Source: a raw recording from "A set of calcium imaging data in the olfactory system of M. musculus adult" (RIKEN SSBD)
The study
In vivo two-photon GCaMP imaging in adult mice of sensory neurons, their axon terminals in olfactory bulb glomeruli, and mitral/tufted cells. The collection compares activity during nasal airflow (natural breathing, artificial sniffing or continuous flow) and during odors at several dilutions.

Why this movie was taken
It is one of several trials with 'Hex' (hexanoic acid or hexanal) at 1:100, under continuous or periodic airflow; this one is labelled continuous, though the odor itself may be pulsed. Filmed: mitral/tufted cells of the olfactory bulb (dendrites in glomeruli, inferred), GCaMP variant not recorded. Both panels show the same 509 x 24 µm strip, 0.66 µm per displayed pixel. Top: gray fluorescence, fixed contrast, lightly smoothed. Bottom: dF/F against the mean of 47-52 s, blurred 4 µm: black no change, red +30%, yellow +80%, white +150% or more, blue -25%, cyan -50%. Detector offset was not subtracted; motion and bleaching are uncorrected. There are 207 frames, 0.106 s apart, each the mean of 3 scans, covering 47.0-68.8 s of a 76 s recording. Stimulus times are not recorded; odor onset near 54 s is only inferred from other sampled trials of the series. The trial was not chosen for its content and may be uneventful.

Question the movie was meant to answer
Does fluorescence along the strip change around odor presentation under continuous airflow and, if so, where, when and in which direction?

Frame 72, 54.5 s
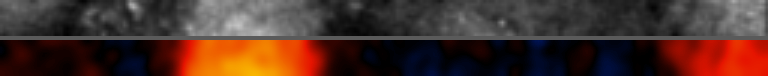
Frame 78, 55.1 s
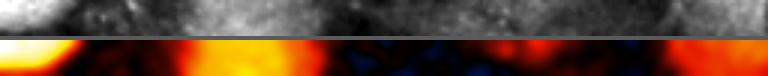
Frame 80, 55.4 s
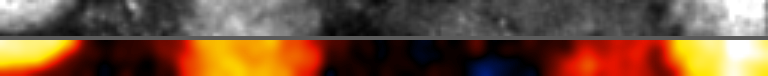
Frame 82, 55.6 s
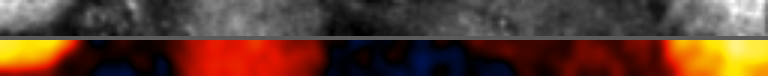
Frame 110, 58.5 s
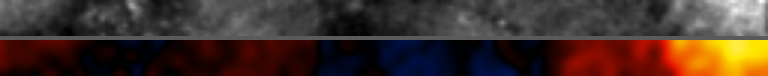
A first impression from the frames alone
Clock-like 0.61 s calcium pulses during the response, although the trial is labelled continuous airflow. Seen: ten pulses about 0.61 s apart (54.5 to about 60.2 s), shared by separate domains. No comparable rhythm appears in the seven seconds before or the eight seconds after, and the kymograph of the central-side domain shows the same separated bands. Established: sniff-coupled activity in mitral/tufted cells normally needs rhythmic airflow or rhythmic odor access. Inference: the drive is intermittent only while odor is present. Odor pulsed by the machine at the artificial-sniff period is the leading explanation. Breathing-linked retronasal flow acting on odor, or a bulbar rhythm unlocked by strong input, are less likely. If no stimulus pulsing existed, this would be a notable rhythm under steady flow.

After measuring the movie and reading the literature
Pulsed odor probably sets the rhythm, not brain
Under steady airflow, three stretches of the imaged strip of one mouse's olfactory bulb pulse every 0.60 s, ten times, only while odor is present, most likely because the apparatus delivers the odor in pulses, since trials with pulsed air run on the same period.

Mitral and tufted cells carry odor signals out of the olfactory bulb. They normally fire in time with sniffing, because breathing brings odor and presses on the sensory neurons. The first reader saw regular pulses in a trial labelled as steady airflow and asked whether the machine or the brain set the beat.

The decisive test, a record of valve, flow or odor concentration, does not exist in these files. The pulses are seen; their cause is inferred. All four trials appear to come from one mouse.

The pulses are real. Three of three named domains gave ten pulses with 13-17 ms scatter. The period is 0.60 s, slightly under the reported 0.61 s. Before odor, 0 of 64 strip positions exceed 4% at this period, while the same measure finds 51 and 56 of 64 in the two pulsed-air trials. Motion is about a tenth of an enlarged pixel, and frame averaging would strongly weaken any faster rhythm that could mimic this one.

The other trials point to the stimulus. The one continuous replicate repeats the train, shifted by 0.41 s in four of four domains, so the beat starts with the odor. The neighbour and right-end domains give ten pulses in four of four trials, at the period of the airflow seen before odor in the pulsed-air trials. There, odor pulses keep a 0.10 s offset from the airflow clock in two of two trials.

The middle domain separates pulsed odor from pulsed air. During odor it follows pulsed air at 12-13%, but shows only 1-2% in the two continuous trials.

Two measurements run against the simple reading. The central-side domain is slightly slower, about 1.65 Hz in the continuous trials, and only partly approaches the clock late in the response. Small residual modulation, up to 4%, rises above background within or beside the middle domain, so weak pulsed flow is not fully excluded. I therefore put an external drive at about 94% and pulsed odor at about 87%.

The record says only that odor may be pulsed. The likely source, Iwata and colleagues 2017, could not be read. The nearest paper opened, PMC9145232, already reports mouse output neurons following pulsed odor, and PMC3027679 reports no slow rhythm under steady odorless flow in rats. What remains is one more instance, by calcium imaging.

The reader's leading explanation is supported, and the finding is ordinary: it most likely recovers the stimulus schedule.

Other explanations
- Airflow itself pulsed during odor only: about 7%. For: same period, small residual modulation in or beside the middle domain. Against: 1-3% at x 420-480 in continuous trials versus 11-17% in periodic ones.
- Breathing-linked or retronasal modulation of constant odor: about 3%. For: pulses only with odor; no breathing record. Against: machine period, 13-32 ms scatter, train re-timed with odor onset.
- Bulbar rhythm released by strong input: about 2%. For: absent without odor; restart at odor onset also fits; the central side is slightly slower. Against: coincidence with the machine period in 4 of 4 trials, ten pulses in each, abrupt stop.
- Motion, sampling or display artefact: about 1%. For: one motion correlation of 0.39 (x axis, Hex_21). Against: shifts of about 0.1 enlarged px, domain-specific signal, none before or after.

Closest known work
- Nearest: PMC9145232 (passages opened). Same: mouse mitral/tufted cells follow pulsed odor (2 Hz coupling in 29 of 70 cell-odor pairs, 20 Hz in 24 of 70). Differs: electrophysiology, breathing mice, no steady artificial flow.
- PMC3027679 (passages opened). Same: continuous odorless nasal airflow gave no slow rhythm (27 trials, 3 rats; its Figure S2), modulated flow did. Differs: rat, electrical recording; in the passages read no odor pulsed into steady flow.
- PMC7378796 (passages opened): breathing-locked GCaMP signals. Differs: natural breathing.
- PMC7335155 (passages opened): sensory-neuron imaging in freely breathing mice; used here only for its citation of Iwata 2017.
- PMC6597857 (search summary only): artificial inhalation with two-photon imaging. Differs: odor drawn by inhalation.
Left as new: only a calcium-imaging instance in one apparent mouse; nothing new in kind.

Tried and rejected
- Hidden 0.6-s rhythm outside odor in continuous trials: not found; the same fit finds it in both periodic trials.
- Motion as source: rejected, with one correlation of 0.39 against.
- Clipping: can flatten right-end peaks, cannot create the unclipped pulses.
- Three-scan averaging: frequencies that would fold to 1.67 Hz (7.8, 11.1, 17.2 Hz) are passed at only 0.19-0.23, so a 40-70% signal would need roughly 170-370% at the source. Unlikely; raw scans were not available.
- Excerpt: only 47.0-68.8 of 76 s shown, so silence outside that window is untested. Display blur mixes neighbouring pixels only.
- Different pulse phase between airflow conditions: right end about 20 ms after its neighbour with steady air, about 25 ms before with pulsed air; clipping and baseline changes prevent a firm reading.
- Side result: the central side pulses at 40-41% in 2 of 2 continuous trials but sinks below baseline with 6-10% pulses in 2 of 2 periodic trials; part reflects a brighter baseline there.

